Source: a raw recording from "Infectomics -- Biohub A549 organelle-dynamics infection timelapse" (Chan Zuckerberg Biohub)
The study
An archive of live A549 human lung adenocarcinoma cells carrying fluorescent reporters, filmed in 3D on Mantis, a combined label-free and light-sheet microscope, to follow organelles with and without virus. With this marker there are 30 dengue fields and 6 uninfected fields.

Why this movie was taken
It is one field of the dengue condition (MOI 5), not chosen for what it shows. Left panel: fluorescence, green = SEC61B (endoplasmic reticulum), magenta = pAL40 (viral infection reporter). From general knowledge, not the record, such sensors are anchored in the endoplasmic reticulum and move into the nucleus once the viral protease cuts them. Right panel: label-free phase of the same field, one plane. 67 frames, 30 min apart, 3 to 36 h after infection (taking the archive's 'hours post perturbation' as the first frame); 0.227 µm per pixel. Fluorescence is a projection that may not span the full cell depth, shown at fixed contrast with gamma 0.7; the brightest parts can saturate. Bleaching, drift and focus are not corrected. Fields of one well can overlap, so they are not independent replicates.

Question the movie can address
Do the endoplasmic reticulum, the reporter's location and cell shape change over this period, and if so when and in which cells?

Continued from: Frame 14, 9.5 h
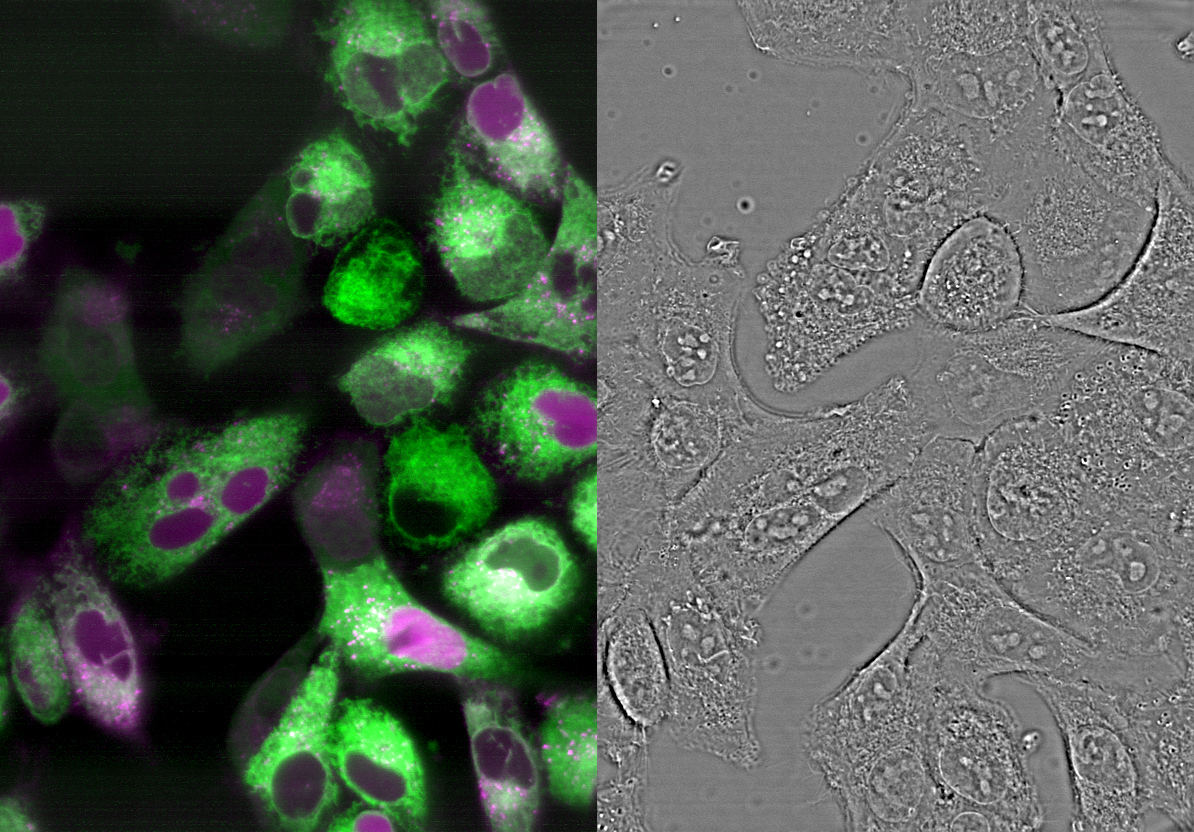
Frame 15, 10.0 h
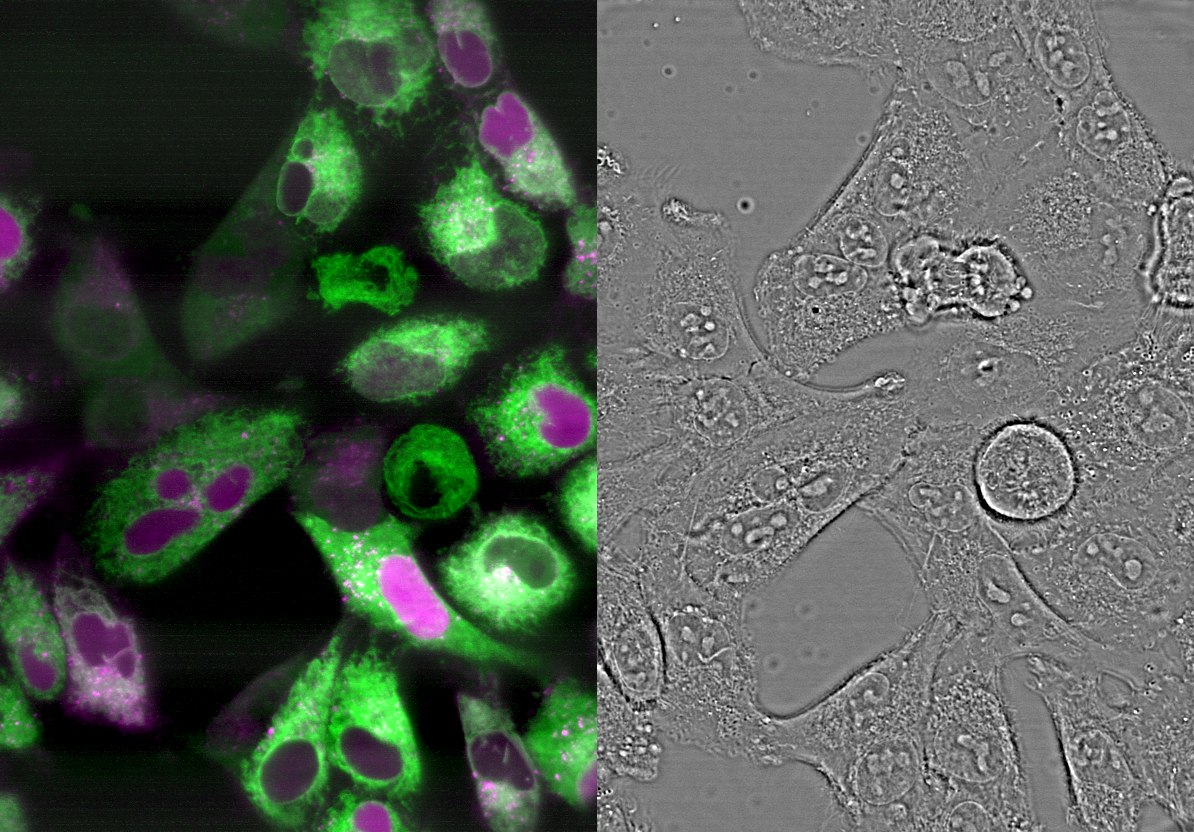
Two of the strongly SEC61B-positive cells are now in mitosis, so the largest ER changes again come from division rather than visible virus activity. The granular cell has pinched into a blebbing, two-lobed body in phase, which fits cytokinesis and supports my reading that it had lost its nuclear envelope by 9.5 h. The central cell, whose nucleus was empty of pAL40, has rounded into a sphere within half an hour. Its ER is reorganised into concentric sheets around an irregular clear region, probably the spindle and chromosomes. The pointed cell at the right edge pulls in its process and rounds, perhaps also to divide, though the field cuts it off.

The cell with the first convincing pAL40 rise stays attached, and its nucleus is now a smooth oval, more evenly and strongly filled. The crease was therefore reversible. The brighter signal fits continuing reporter release and import, although the nucleus's changed shape or depth could contribute.

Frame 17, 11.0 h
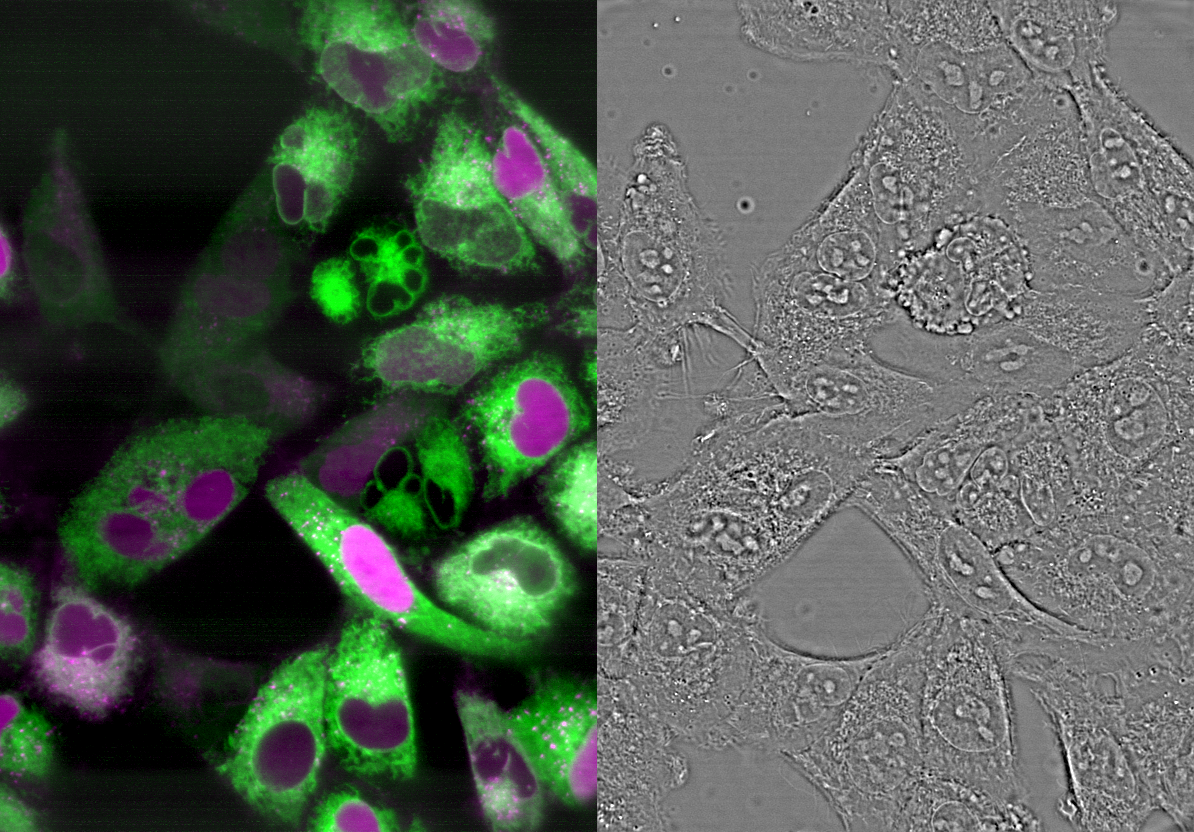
The central cell completes division: two daughters with ring-like ER are present by 10.5 h and flatten by 11 h. SEC61B rims several separate rounded compartments in one daughter and an elongated one in the other. These are probably nuclear lobes or micronuclei from envelopes re-forming around unevenly gathered chromosomes, though vacuoles are possible.

The granular cell remains a rounded, blebbing mass and now holds a cluster of SEC61B-rimmed compartments beside a compact ER-rich body without a clear nucleus. My cytokinesis reading at 10 h was too confident: faulty or unequal division, or fragmentation in a dying cell, fits too. Neither cell carries detectable pAL40, so their dark compartments say nothing about protease.

Elsewhere nuclear reporter is becoming a general response. The cell with the first convincing rise narrows into a spindle yet keeps the strongest signal, so that localisation survives a large shape change, and nuclei in the attached right-hand cell and the upper right cell now hold roughly half as much, with cytoplasmic pAL40 low around the right-hand one. Parallel gains in a cell that has not divided here fit protease release better than mitotic mixing. The rounded right-edge cell has respread, but division is unconfirmed.

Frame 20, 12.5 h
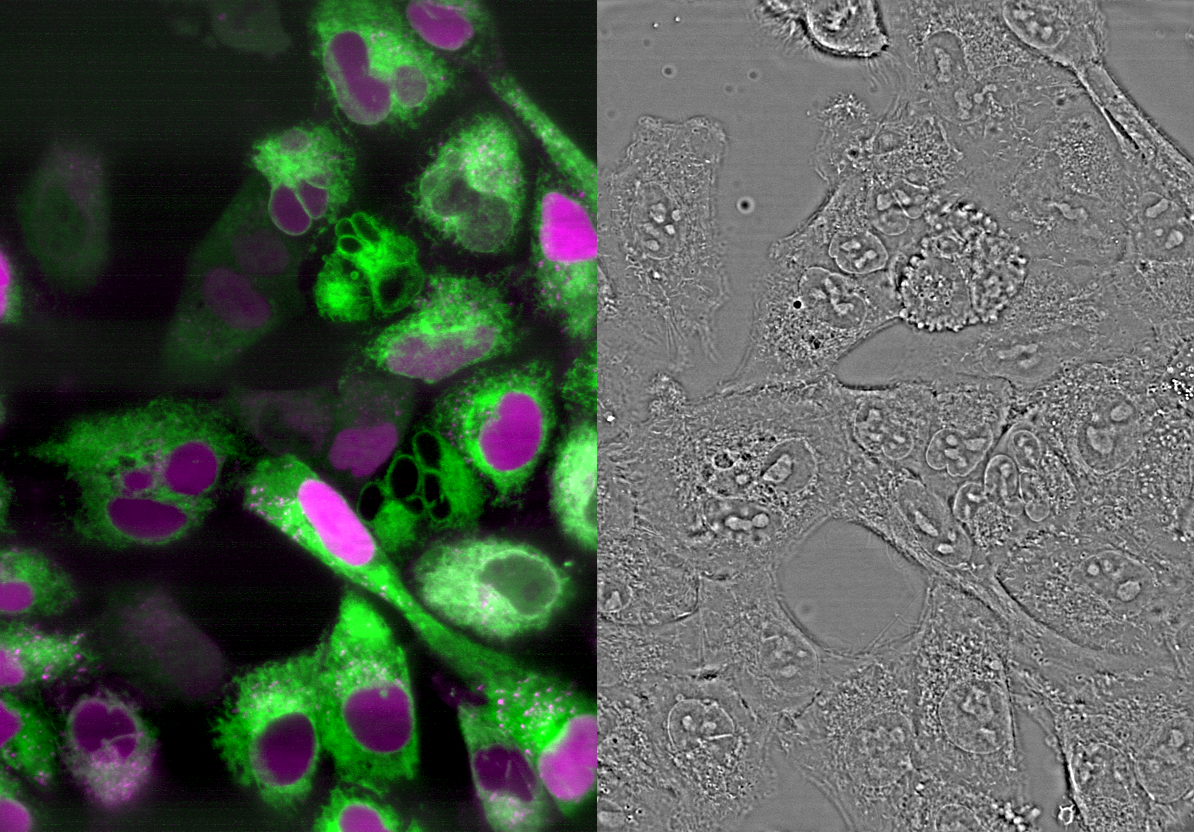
Nuclear pAL40 is now widespread, with nearly twenty nuclei in the field filled above their surrounding cytoplasm, so the response is shared by most reporter-carrying cells. Protease becoming active over the same few hours would explain this. The faint-SEC61B cell beside the central daughters brightens from a diffuse haze to a distinct filled nucleus by 12 h, without rounding here; settling into focus could also sharpen it. Nuclei in the upper cluster and just below the granular cell rise more modestly. The spindle cell stays the strongest as it advances, trailing a thinner tail. The large pale cell with the C-shaped nucleus is an exception, keeping pAL40 on its ER.

The central daughters keep separate SEC61B-rimmed compartments without pAL40, and phase now shows nucleolus-like bodies in several, making nuclear lobes or micronuclei likelier than vacuoles. The granular cell still has not respread; its compact ER mass rejoins the compartment cluster, favouring failed division or slow degeneration over normal cytokinesis.

In the multilobed cell, a phase-dark, ER-excluding body at 11.5 h gives way to smaller ones, and its smallest nuclear lobe rounds up and persists.

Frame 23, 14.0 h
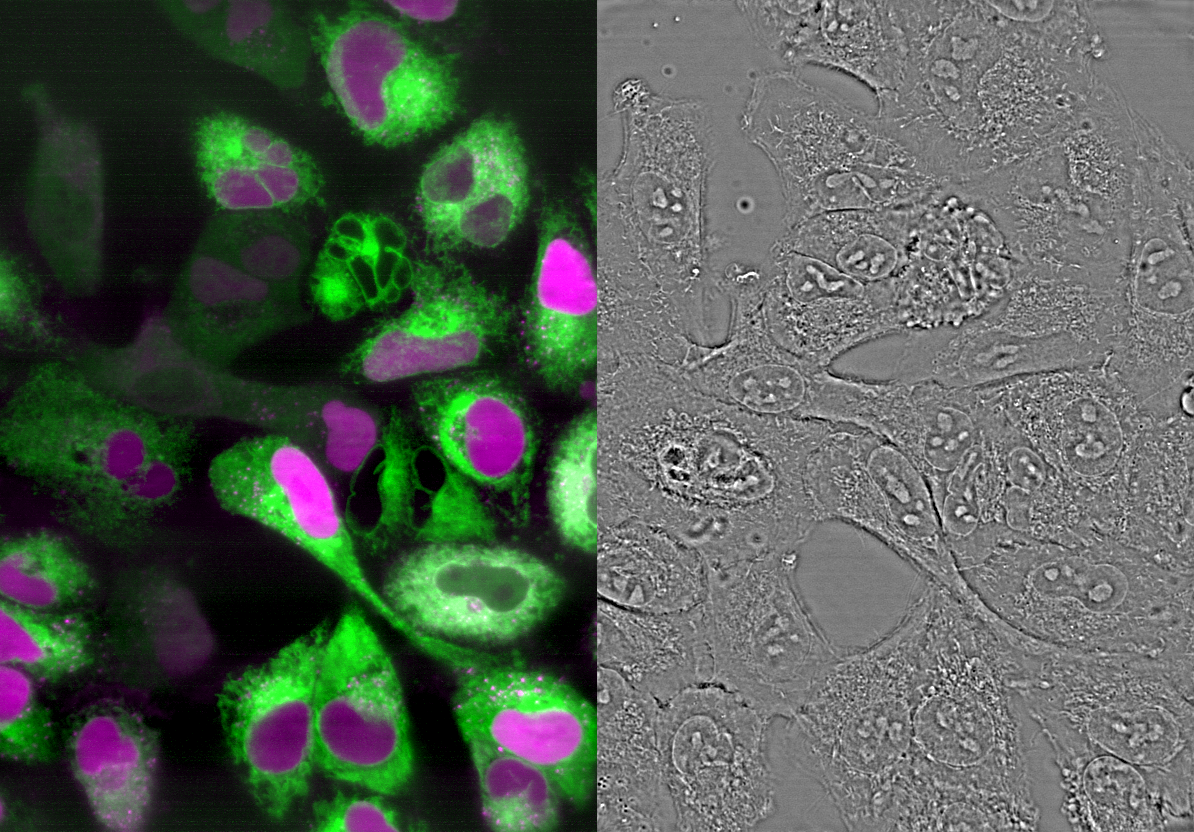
Nuclear pAL40 keeps rising across the field rather than levelling off. From 12.5 to 14 h it climbs in the faint-SEC61B cell, whose nucleus turns lobed, in the cell below the granular one, in the upper-cluster nuclei, in the lower pair and at the left edge. A gain shared by so many attached cells makes a focus effect unlikely and fits continuing protease release and import. In the uppermost cell, SEC61B also gathers into a dense patch beside the filling nucleus. Perinuclear ER signal rises with reporter entry in other dengue-infected cells (PMC9640912), but one such patch could equally come from a change of cell shape.

The central daughters' many SEC61B-rimmed compartments give way to fewer, larger ones by 13.5 h, still without pAL40. Connected lobes smoothing out or turning as the cells spread now seem likelier than separate micronuclei.

The granular cell becomes packed with thin-walled, petal-like compartments and stays rounded and blebbed. These may be nuclear lobes or micronuclei after a faulty division, or vacuoles. It carries no pAL40, so its infection state is unknown.

The multilobed cell's SEC61B dims as its large lower nuclear profile leaves the fluorescence view and phase-dark bodies gather beside the remaining nucleus. Thinning, movement in depth or stress could explain this; nucleolus-like material remains in phase.

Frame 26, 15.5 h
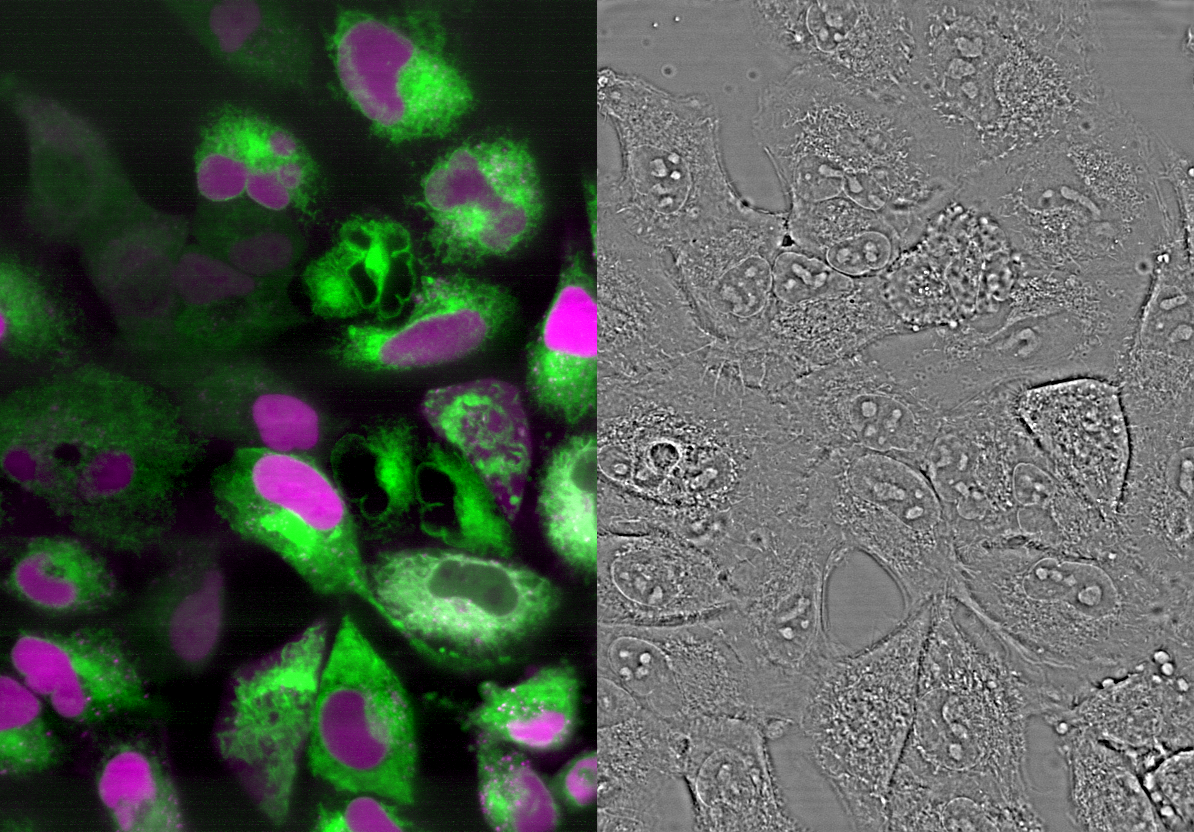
Nuclear pAL40 is lost abruptly from two cells, probably because they enter mitosis and their nuclear envelopes break down. The strongly labelled cell beside the central daughters and the left member of the lower pair both keep filled nuclei through 15 h. By 15.5 h SEC61B strands fill the former nuclear space in each, and weak pAL40 lies around the ER. The first has also contracted into an angular, bright-edged shape, so injury or envelope rupture remains possible.

The lower right cell gives the better example: it rounds by 15 h with dimmer, blurred nuclear reporter, and by 15.5 h a small cell with a re-filled nucleus and a likely sister at the field edge replace it. The nuclear reporter therefore appears soluble and quickly re-imported, as expected of a cleaved form but not proof of one. High nuclear signal evidently does not block division.

A phase-dense, round body that excludes ER, probably a vacuole, now separates the multilobed cell's nuclear lobes. The granular cell stays blebbed, its compartments fewer and larger.

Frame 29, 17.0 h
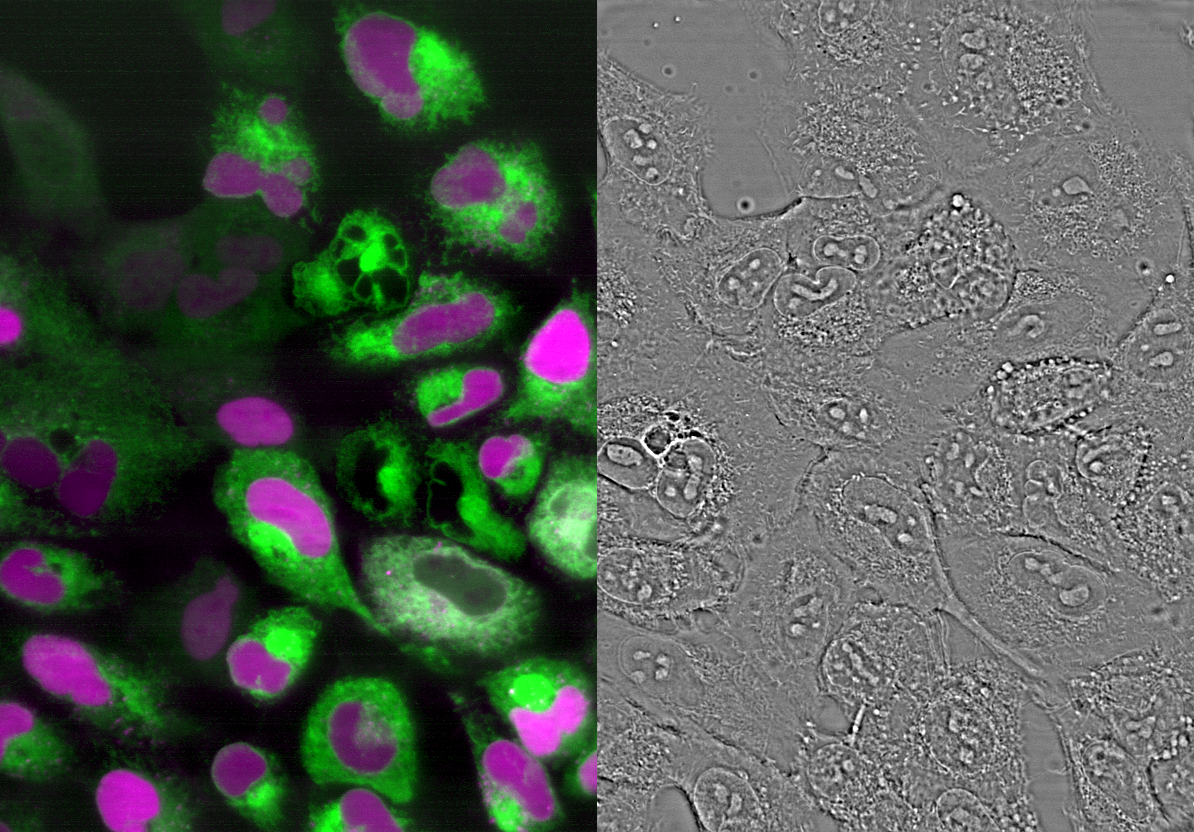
Both cells that lost nuclear pAL40 at 15.5 h were in mitosis, so injury to the angular cell is ruled out. Each is compact and rounded at 16 h with its SEC61B gathered into a peripheral shell, and two daughters with refilled nuclei replace it by 16.5 h. Those nuclei enlarge by 17 h. Rapid re-import after envelope re-formation supports a soluble nuclear pool, but again does not prove cleavage.

The large pale cell beside the spindle cell offers a useful contrast: its pAL40 remains with the ER and its nucleus stays comparatively dark, as expected of uncleaved reporter.

In the lower right cell, SEC61B condenses into a rounded mass pressed against the indented nucleus. Dengue can remodel ER near the nucleus, but recent division could also explain this. The left-edge multilobed cell's two main nuclear profiles broaden, so lasting nuclear loss is unlikely, while vacuole-like bodies accumulate between them. The granular cell keeps its compartments without pAL40.

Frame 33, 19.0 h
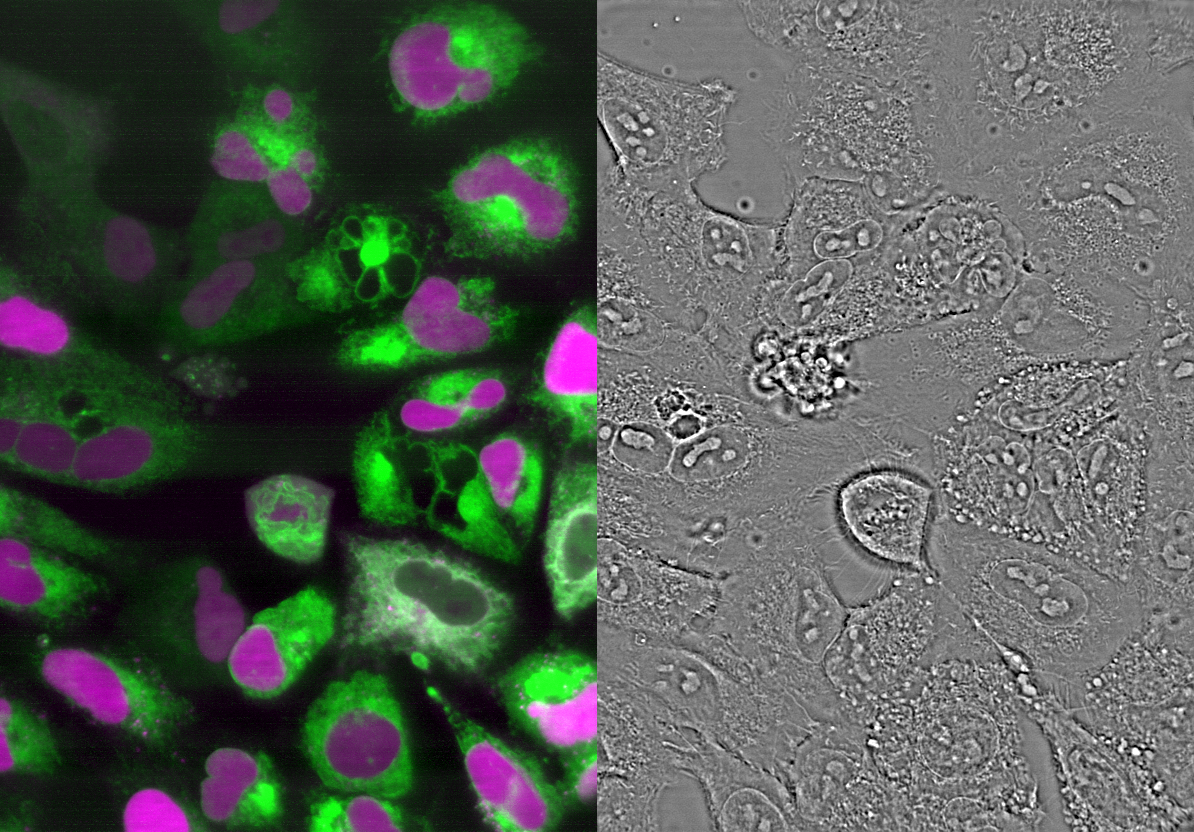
The first clear cell death comes just as the spindle cell enters mitosis. The faint-SEC61B cell above the spindle cell keeps a smooth, pAL40-filled nucleus through 18.5 h. By 19 h that nucleus is gone, and a cluster of blebs with only dim, speckled reporter lies nearly in its place. This probably is apoptosis with leakage of soluble reporter; one death cannot show that dengue caused it.

The spindle cell, which gave the first convincing nuclear rise, stays filled until 18 h. At 18.5 h SEC61B strands cross its nuclear area, pAL40 spreads through the cytoplasm and the edges pull in. By 19 h it is rounded with curved ER sheets, as expected after nuclear envelope breakdown. So the loss of nuclear reporter here means mitosis, while next door it means death.

Just below, one cell's dense ER mass beside the nucleus disperses by 19 h, so such masses can be reversible. The lower right cell keeps its own, making recent division a weaker explanation there. The large pale cell still holds pAL40 on ER.

